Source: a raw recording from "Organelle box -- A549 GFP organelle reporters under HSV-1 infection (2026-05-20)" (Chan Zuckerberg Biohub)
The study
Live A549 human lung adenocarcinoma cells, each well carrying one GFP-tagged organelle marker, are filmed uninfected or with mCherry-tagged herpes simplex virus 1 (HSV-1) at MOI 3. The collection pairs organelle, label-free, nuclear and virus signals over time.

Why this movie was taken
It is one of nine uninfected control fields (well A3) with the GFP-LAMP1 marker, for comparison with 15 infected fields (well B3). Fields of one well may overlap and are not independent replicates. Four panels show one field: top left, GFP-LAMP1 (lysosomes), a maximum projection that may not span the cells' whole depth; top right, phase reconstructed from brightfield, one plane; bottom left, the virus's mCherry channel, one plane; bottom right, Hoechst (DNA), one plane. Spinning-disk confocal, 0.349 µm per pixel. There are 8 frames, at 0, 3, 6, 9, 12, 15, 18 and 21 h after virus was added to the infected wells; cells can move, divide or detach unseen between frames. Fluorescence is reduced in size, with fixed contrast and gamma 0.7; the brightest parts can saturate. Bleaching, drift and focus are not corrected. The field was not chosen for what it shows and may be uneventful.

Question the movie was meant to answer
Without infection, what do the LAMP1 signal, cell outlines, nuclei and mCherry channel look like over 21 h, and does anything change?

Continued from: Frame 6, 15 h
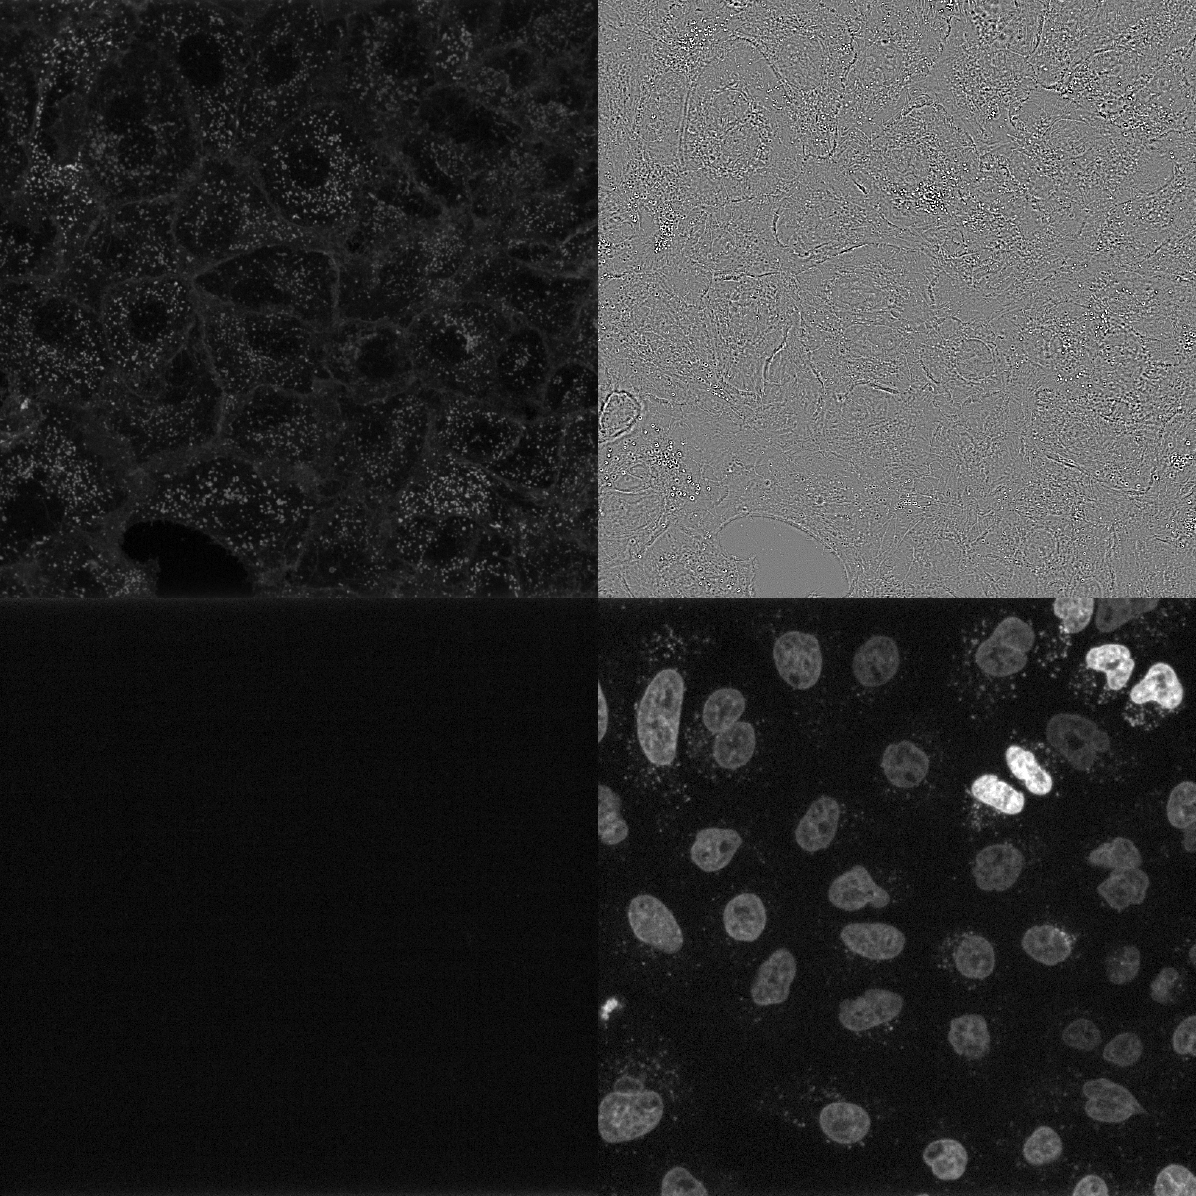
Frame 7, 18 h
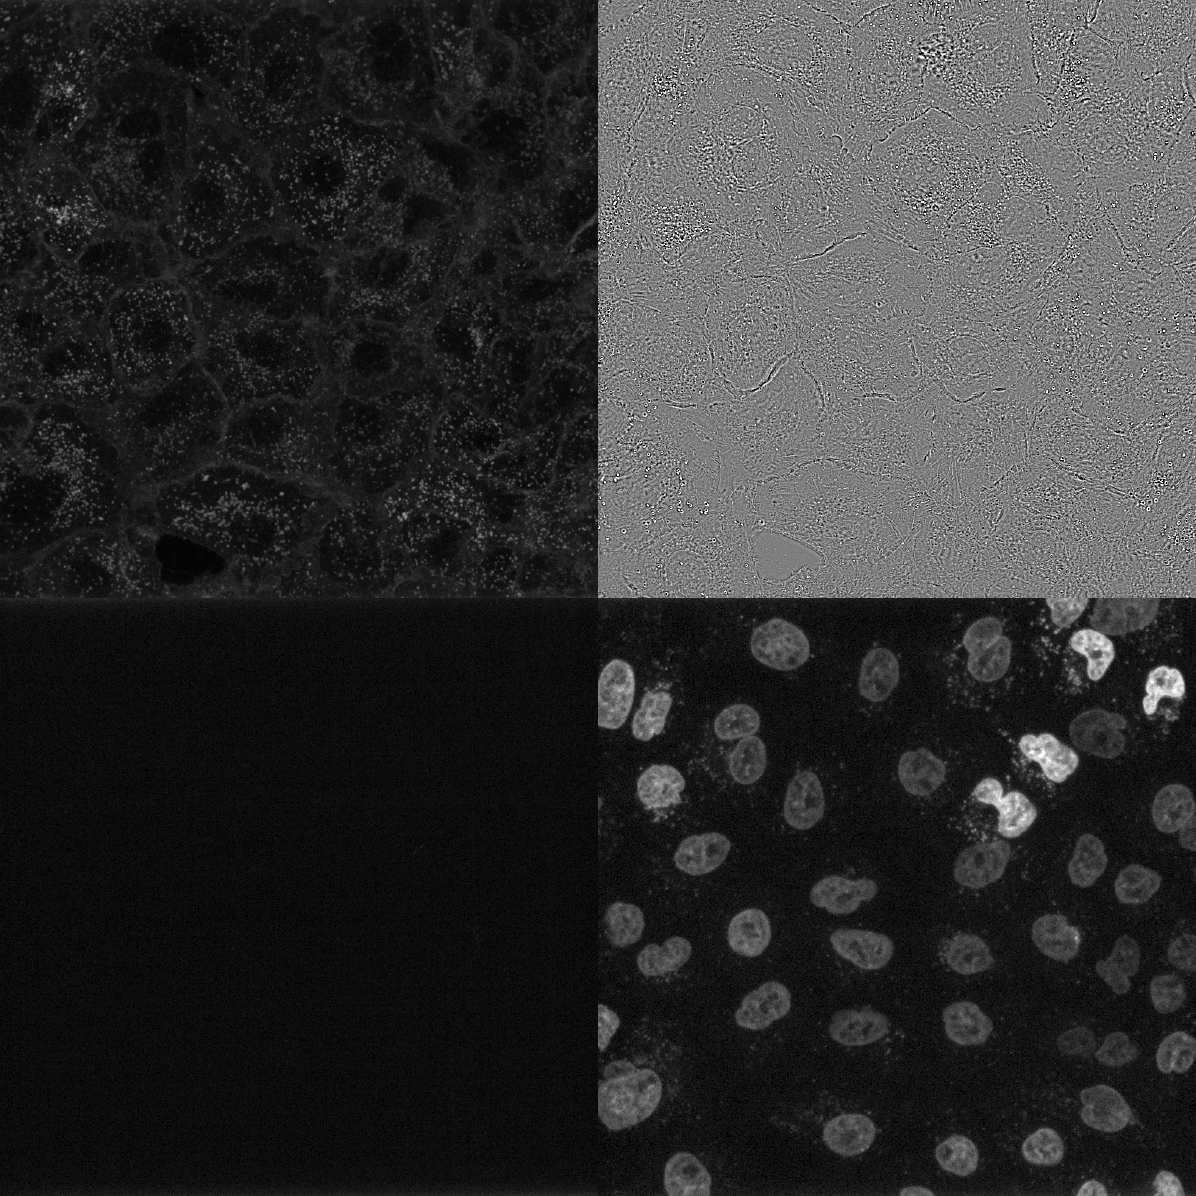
The strongly stained daughters are remodelling their nuclei in interphase. The smooth, elongated pair has grown about a quarter larger in plane and dimmer, as expected when chromatin decondenses and the same DNA fills more space. One is now two-lobed and the other a narrow-necked dumbbell. Both were smooth at 15 h, so lobing can develop within 3 h of interphase, probably through cytoskeletal forces or a soft envelope. Hoechst specks cluster in the concavities; since such specks coincide with LAMP1, they are probably lysosomes, perhaps gathered near the centrosome. The other intense pair stays notched and has moved apart.

Division probably continues: the long nucleus at upper left has been replaced by two coarse-textured ones about half its size. Its cell held unusually bright lysosomes, and bright LAMP1 puncta now lie beside both nuclei, which supports sisterhood because A549 lysosomes are shared out at division [PMC3400648]. The rounded left-edge cell has gone and a nucleus now lies near its site in a flat cell, favouring division, but a second daughter cannot be assigned. The touching lobed nuclei at the right have separated and smoothed, fitting early G1 daughters migrating apart.

Cells have nearly sealed the lower gap. LAMP1 puncta remain dispersed, and mCherry stays blank.

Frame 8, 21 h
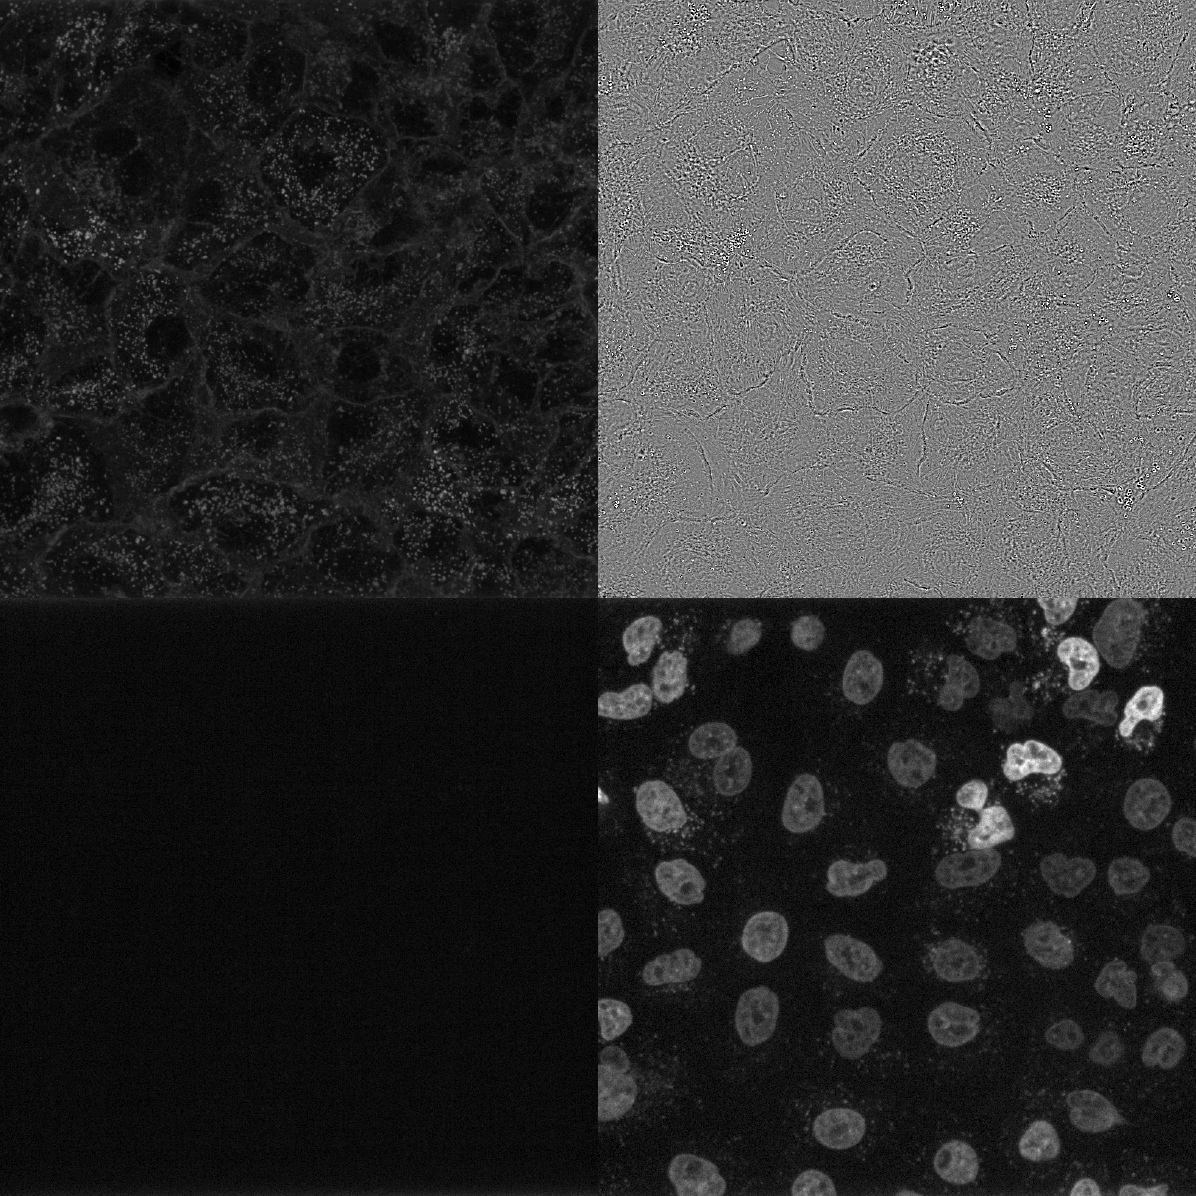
The cells have sealed the lower gap and now form an almost continuous sheet, built by spreading and adding daughters. Growth continues: the large round nucleus near the top has been replaced by two small, evenly stained ones, fitting early G1 daughters, though mitosis was again unseen. A small hole beside them may mark where the dividing cell pulled away from its neighbours. A large, faintly stained nucleus among the intense ones has also given way to two dim, irregular nuclei in dark, LAMP1-bordered cell spaces, probably another division.

The intense dumbbell's neck has thinned until its lobes look like a small and a large nucleus barely touching. They flank one cluster of Hoechst specks and probably share a cell; a bridge outside this plane could remain. Its presumed sister has reshaped, and its concavity and speck cluster now lie on another side. Their moving together supports lysosomes gathering at a perinuclear hub, perhaps around the centrosome, that indents the nucleus.

LAMP1 still marks dispersed and perinuclear puncta, with faint cell outlines and no sheet-wide reorganisation. mCherry remains blank. Over 21 h, uninfected cells therefore spread, probably divided repeatedly and reshaped nuclei without clear death, so division, rounding or lobed nuclei alone cannot signify infection.

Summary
Uninfected A549 cells spread, migrate and divide until they form an almost continuous sheet, while lysosomes stay dispersed for degradation and recycling. At 0 h they form islands with 31% of the substrate open, and one cell has clumped DNA and retraction fibres. By 3 h two small nuclei lie nearby, so it probably divided. From 3 to 9 h cells close gaps, while others round up and are replaced by flat cells, often with paired nuclei. At 12 h an intensely Hoechst-stained, two-lobed nucleus has become a condensed chromosome mass; at 15 h two daughter nuclei have replaced it, and its oval neighbour has probably divided too. Their daughters are lobed by 18–21 h. Open substrate falls to 8% at 12 h and 1% at 15 h, leaving one tiny hole at 21 h. Visible nuclei rise from about 20 to about 50. A549 cells doubling every 22–23 h [PMC3400648] would not quite double, so migration into the field or into the imaged plane probably adds to division. Mitosis itself mostly falls between frames.

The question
The movie answers it partly. Without infection, LAMP1 marks dispersed and perinuclear puncta at every time, without sheet-wide clustering. The brightest puncta fade by about half over 21 h, with least change from 6 to 9 h; two other fields of this well fade similarly, so fading is not peculiar to this field. Bleaching, crowding, flattening or focus could explain it. Cell outlines do change: islands become an almost sealed sheet, with rounding at 6, 9, 12 and 15 h. Nuclei multiply and change shape, but most keep smooth interphase chromatin with dark nucleoli. mCherry stays flat throughout, the clearest result. In one infected field checked, mCherry rises from 9 h and a nearly full sheet opens to 37% bare substrate, the opposite course; that field began denser, so the wells do not match in crowding. No cell clearly dies here, although one hidden between frames would be missed. Three fields of one well do not measure independent variation.

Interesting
1. Intense Hoechst staining passes from two cells to all four presumed daughters (0–21 h). These nuclei are 3–5 times brighter per area than most, but the mothers are only 1.3–1.8 times larger in plane. From 3 to 18 h, lysosomes near them also hold about twice as much Hoechst signal without brighter LAMP1. More dye in the cell, for example through weak ABCG2 export, therefore fits better than extra DNA alone. Inheritance is fairly likely, the cause unproven. Inhibiting ABCG2 should make neighbours equally bright if export is responsible; a DNA stain after fixation would measure ploidy.

2. Nuclei become lobed within one interphase, and Hoechst specks gather in their concavities (15–21 h). The specks coincide with LAMP1 puncta, so many are probably lysosomes. An organelle hub around the centrosome may press on a soft envelope; in HL-60 cells, dynein pulling along microtubules near the centrosome is proposed to fold the nucleus [PMC516025]. Reshaping is clear, the mechanism a guess. Labelling centrosomes and lamin A/C, and disrupting microtubules or dynein, would test it.

3. The two-lobed nucleus yields one chromosome mass and two similar daughters (0–15 h). A broad bridge at 0 h favours one lobed nucleus over a binucleate cell, and its total stain resembles its oval neighbour's. An odd nuclear shape therefore need not prevent two-way division. Division is likely, ploidy uncertain. Filming every few minutes with tubulin and histone markers, then counting chromosomes by FISH, would tell.

